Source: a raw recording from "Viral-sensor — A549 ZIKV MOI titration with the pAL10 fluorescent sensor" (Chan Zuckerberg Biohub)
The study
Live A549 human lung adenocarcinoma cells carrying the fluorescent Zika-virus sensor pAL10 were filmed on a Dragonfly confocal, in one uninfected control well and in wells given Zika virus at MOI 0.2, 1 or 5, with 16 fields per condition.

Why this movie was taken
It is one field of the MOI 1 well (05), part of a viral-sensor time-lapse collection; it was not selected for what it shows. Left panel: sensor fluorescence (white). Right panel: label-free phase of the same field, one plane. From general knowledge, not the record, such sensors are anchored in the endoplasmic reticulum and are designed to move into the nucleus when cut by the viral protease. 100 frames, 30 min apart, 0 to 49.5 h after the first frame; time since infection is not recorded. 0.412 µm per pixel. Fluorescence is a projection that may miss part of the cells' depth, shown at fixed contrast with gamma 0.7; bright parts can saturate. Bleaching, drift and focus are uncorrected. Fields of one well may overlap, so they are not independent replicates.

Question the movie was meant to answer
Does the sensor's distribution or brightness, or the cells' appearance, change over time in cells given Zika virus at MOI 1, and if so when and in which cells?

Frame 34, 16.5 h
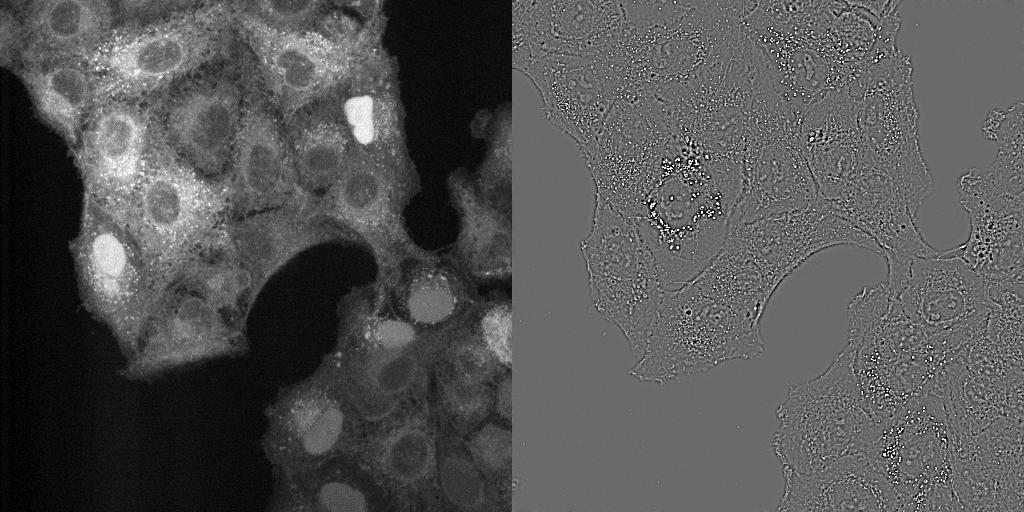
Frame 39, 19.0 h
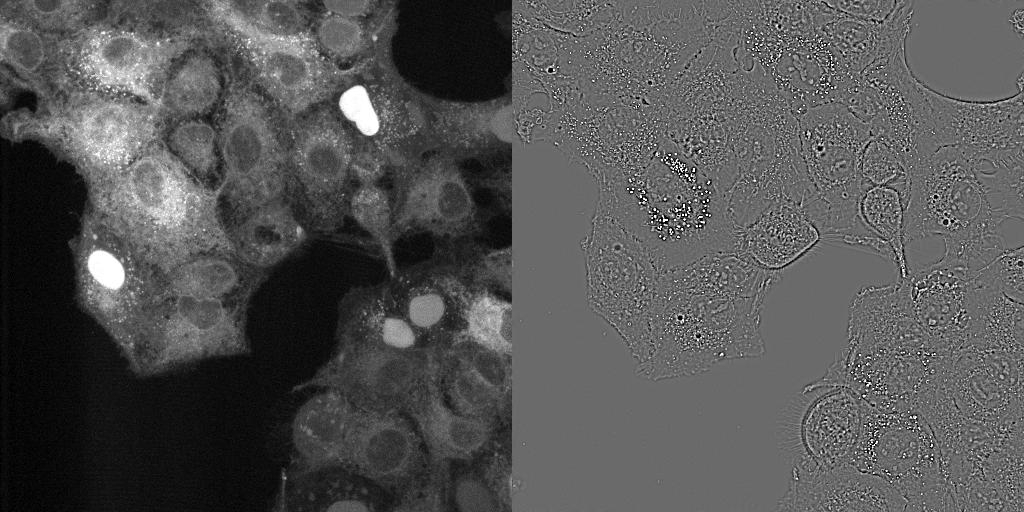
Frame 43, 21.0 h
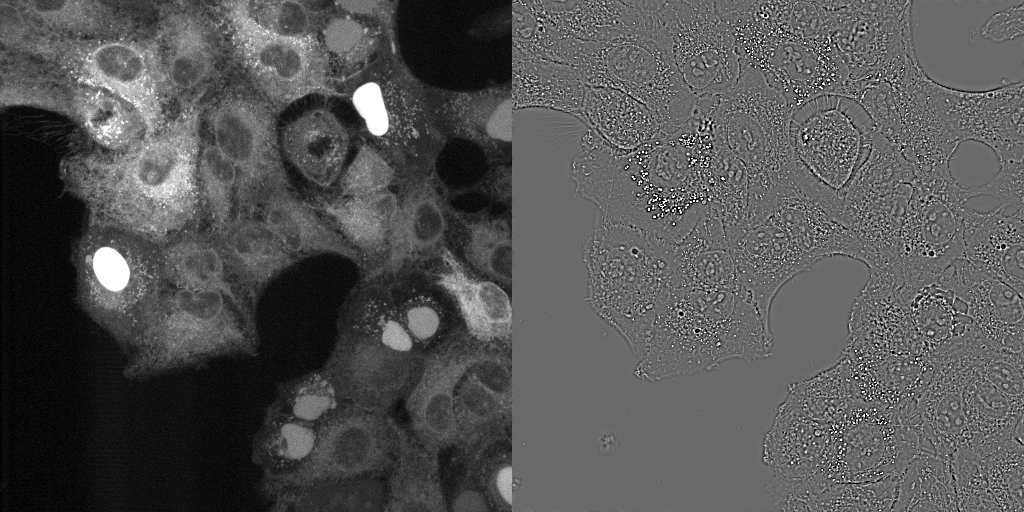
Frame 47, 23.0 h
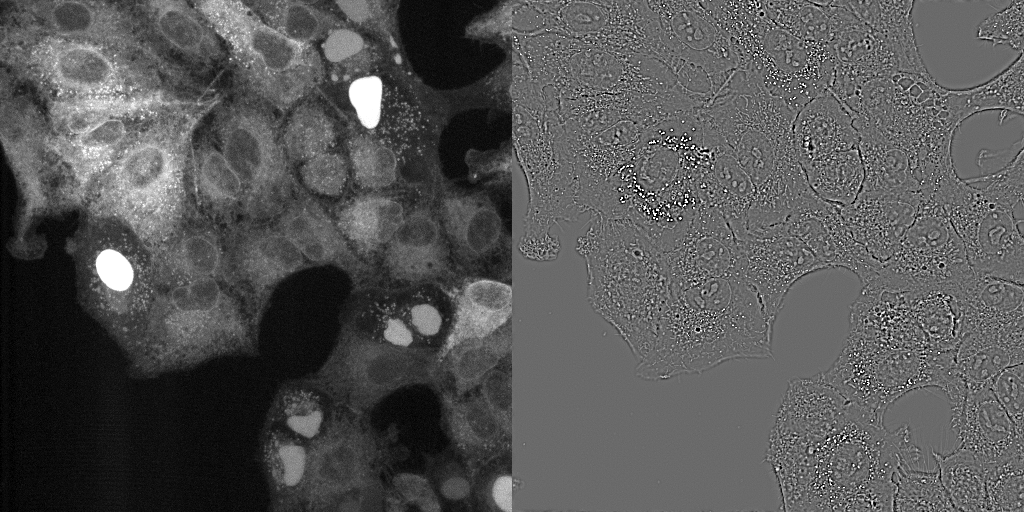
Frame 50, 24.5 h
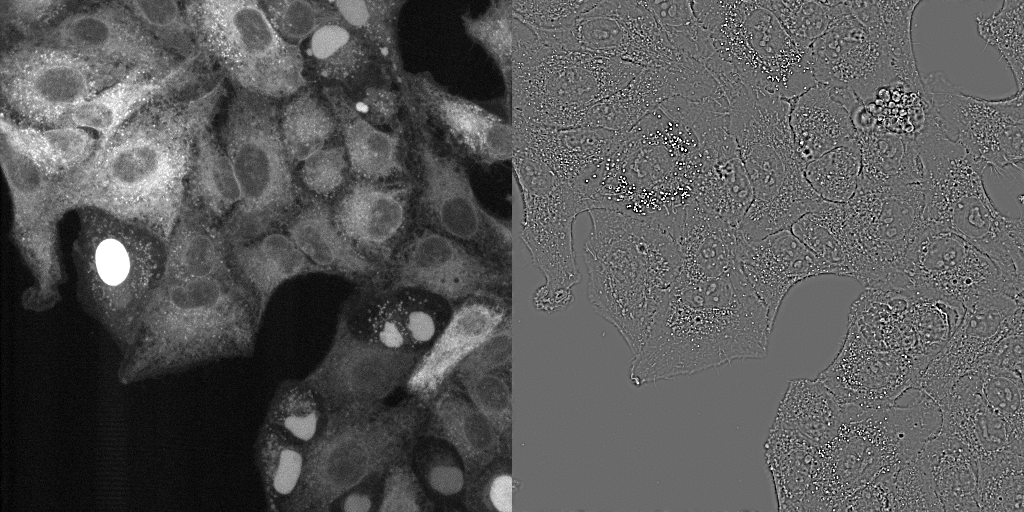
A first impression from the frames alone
Cells with released sensor appear to take longer over mitosis than unconverted cells in the same field. Seen: unconverted cells usually pass from a dark chromosome patch to two bodies within about one 30 min step (upper-left at 21 to 21.5 h and 25.5 to 26 h, lower island at 27 to 27.5 h, dark-patch cell at 27.5 to 28 h). Converted cells take longer from loss of the filled nucleus to two bodies: about 1.5 h in the lower-island cell (18.5 to 20 h), about 2 h in the spindle cell (33 to 35 h) and about 1.5 h in the upper-right cell (40 to 41.5 h). Inference: infection may delay spindle assembly or anaphase. In other work Zika virus disturbs centrosomes and mitosis. Caveat: the two groups use different start markers, and few cells are compared at 30 min sampling.

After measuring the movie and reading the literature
Zika-converted cells take longer over mitosis than neighbours
In three films of Zika-treated cells, all 7 scoreable dividing cells whose virus sensor had already moved into the nucleus spent about 1 to 1.5 hours between losing the nucleus and splitting, while most of 19 unconverted dividing cells took about half an hour; whether the virus causes this was not tested.

The decisive controls are missing: uninfected divisions were not counted on the same clock, scoring was not blind, and there is no virus-free released sensor. What follows is a difference between cells in infected wells, not a proven effect of the virus.

When a cell enters mitosis its nuclear envelope breaks down. Sensor held in a converted nucleus then spreads through the cell, and in unconverted cells the nuclear rim is lost and chromosomes appear as a dark patch. Both mark nearly the same step. I counted frames with no interphase nucleus and no completed cleavage.

In the main movie the three converted cells took 2-3, 3 and 3 frames. Thirteen unconverted cells took 0 or 1, with a doubtful second frame in three. Two converted MOI 5 cells took 2-3 and two in another MOI 1 field took 3 and 2, read only at overview scale. In all, 7 of 7 converted cells took at least 2 frames. With scoring least favourable to the claim the means are 2.4 against 1.2 for 19 unconverted cells, about 1.2 h against 0.6 h (permutation p = 0.0003). That p pools wells and treats cells as independent. The groups then overlap: 4 of 7 and 5 of 19 sit at 2 frames. The MOI 5 field alone shows no significant difference (p = 0.43).

Could the recording make this? Frames are single time points, not averages, but 30 min steps blur each duration by up to a frame either way. Sensor may leak before breakdown, as in the left-margin cell, adding up to a frame. A projection that misses depth, or a tilted division, could hide a cleavage. Phase rounding lasting two to three frames in two converted cells argues that neither explains everything. Brightness is an imperfect rival: three bright unconverted cells took 0-1 frame, but one multinucleate bright cell took 1-2.

In two uninfected fields a classifier found plate-like candidates, and three inspected as text were divisions with one plate frame. This is weak, since the classifier sees only plates.

Three cells dividing near conversion took 1, 2 and 1-2 frames, so any dependence on infection time is a guess. Spindle or centrosome damage is plausible but untested here. The nearest paper opened (PMC5180086) filmed abnormal divisions in Zika-infected neural progenitors; the passages read give no duration. What may be new is the link, cell by cell, between sensor state and mitotic length.

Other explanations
1. Different start markers (about 0.15 as the whole explanation). For: released sensor can leave early; in the left-margin cell the cytoplasm brightens one frame before the nucleus empties. Against: dropping doubtful converted frames while keeping doubtful unconverted ones leaves a gap of 1.2 frames, and phase rounding lasts 2-3 frames in two converted cells.

2. Projection or tilt (about 0.1). For: the projection may miss depth, and a division tilted out of plane would look undivided for longer; Zika is reported to misplace spindles (PMC5303270). Against: phase shows the same rounding and two bodies in the main-movie cells. It cannot be excluded to one frame.

3. Missed fast converted divisions (about 0.1). For: search by eye. Against: filled daughters stay visible; none with n under 2 was seen.

4. Free nuclear sensor or light toxicity (about 0.2). For: converted nuclei are very bright, and light can prolong mitosis (PMC10620154, abstract only); the very bright multinucleate D9 took 1-2 frames. Against: bright unconverted cells U7, U9 and U10 took 0-1, and dim converted cells (upper-right, D1) were slow. No virus-free released sensor to compare.

5. Later time or crowding (about 0.1). Against: fast unconverted divisions at MOI 5 frames 66 and 76, slow converted one at frame 30.

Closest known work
Nearest opened: PMC5180086 (passages). Zika in human neural progenitors, live H2B-mCherry imaging every 10 min, at least 500 mitoses per condition. Same: abnormal mitosis seen live. Differs: scores laggards, multipolarity and death per culture; no mitotic duration in the passages read; no per-cell infection sensor; other cell type. Left as new: duration compared with sensor state cell by cell, in A549 cells.

PMC5303270 (passages): fixed HeLa, RPE-1, CHME-5 and ReN cells with extra centriolar foci, multipolar and misplaced spindles. Same: Zika disturbs spindles, a plausible cause of delay. Differs: fixed cells, no duration in the passages read.

Abstracts only, not opened: PMC11296703 (centrosome loss prolongs mitosis; no virus), PMC9640912 (protease-cleaved dengue reporter, endoplasmic reticulum), PMC7354628 (viral protease alters nuclear pores, possible early leakage), PMC10620154 (light prolongs mitosis).

The search was limited to a few queries in open papers, so absence of a duration report is weak evidence.

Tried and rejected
- A phase-ring detector for rounded cells: weakly rounded known mitoses scored no higher than background, so its track lengths were not used as durations in any movie. The planned phase-only blind timing therefore failed.
- A dark-blob detector: fired on ordinary nuclei and missed two known divisions. Kept only as input to a classifier, which ranked 3 held-out MOI 5 plates within the top 8 and recovered second-field divisions. It recognises plate-like frames only, so it cannot rule out a longer pre-plate stage in controls. Some control hits ran over many frames at one slowly moving place in field 0_3_003001; this was taken to be a vacuolated cell but was not inspected.
- Control sheets and second-field zooms: requested after the picture limit.
- X14: death, not division. D3: possible 4-frame mitosis excluded because a neighbour moved in.
- Field 0_5_000000: no cells in the frames viewed.

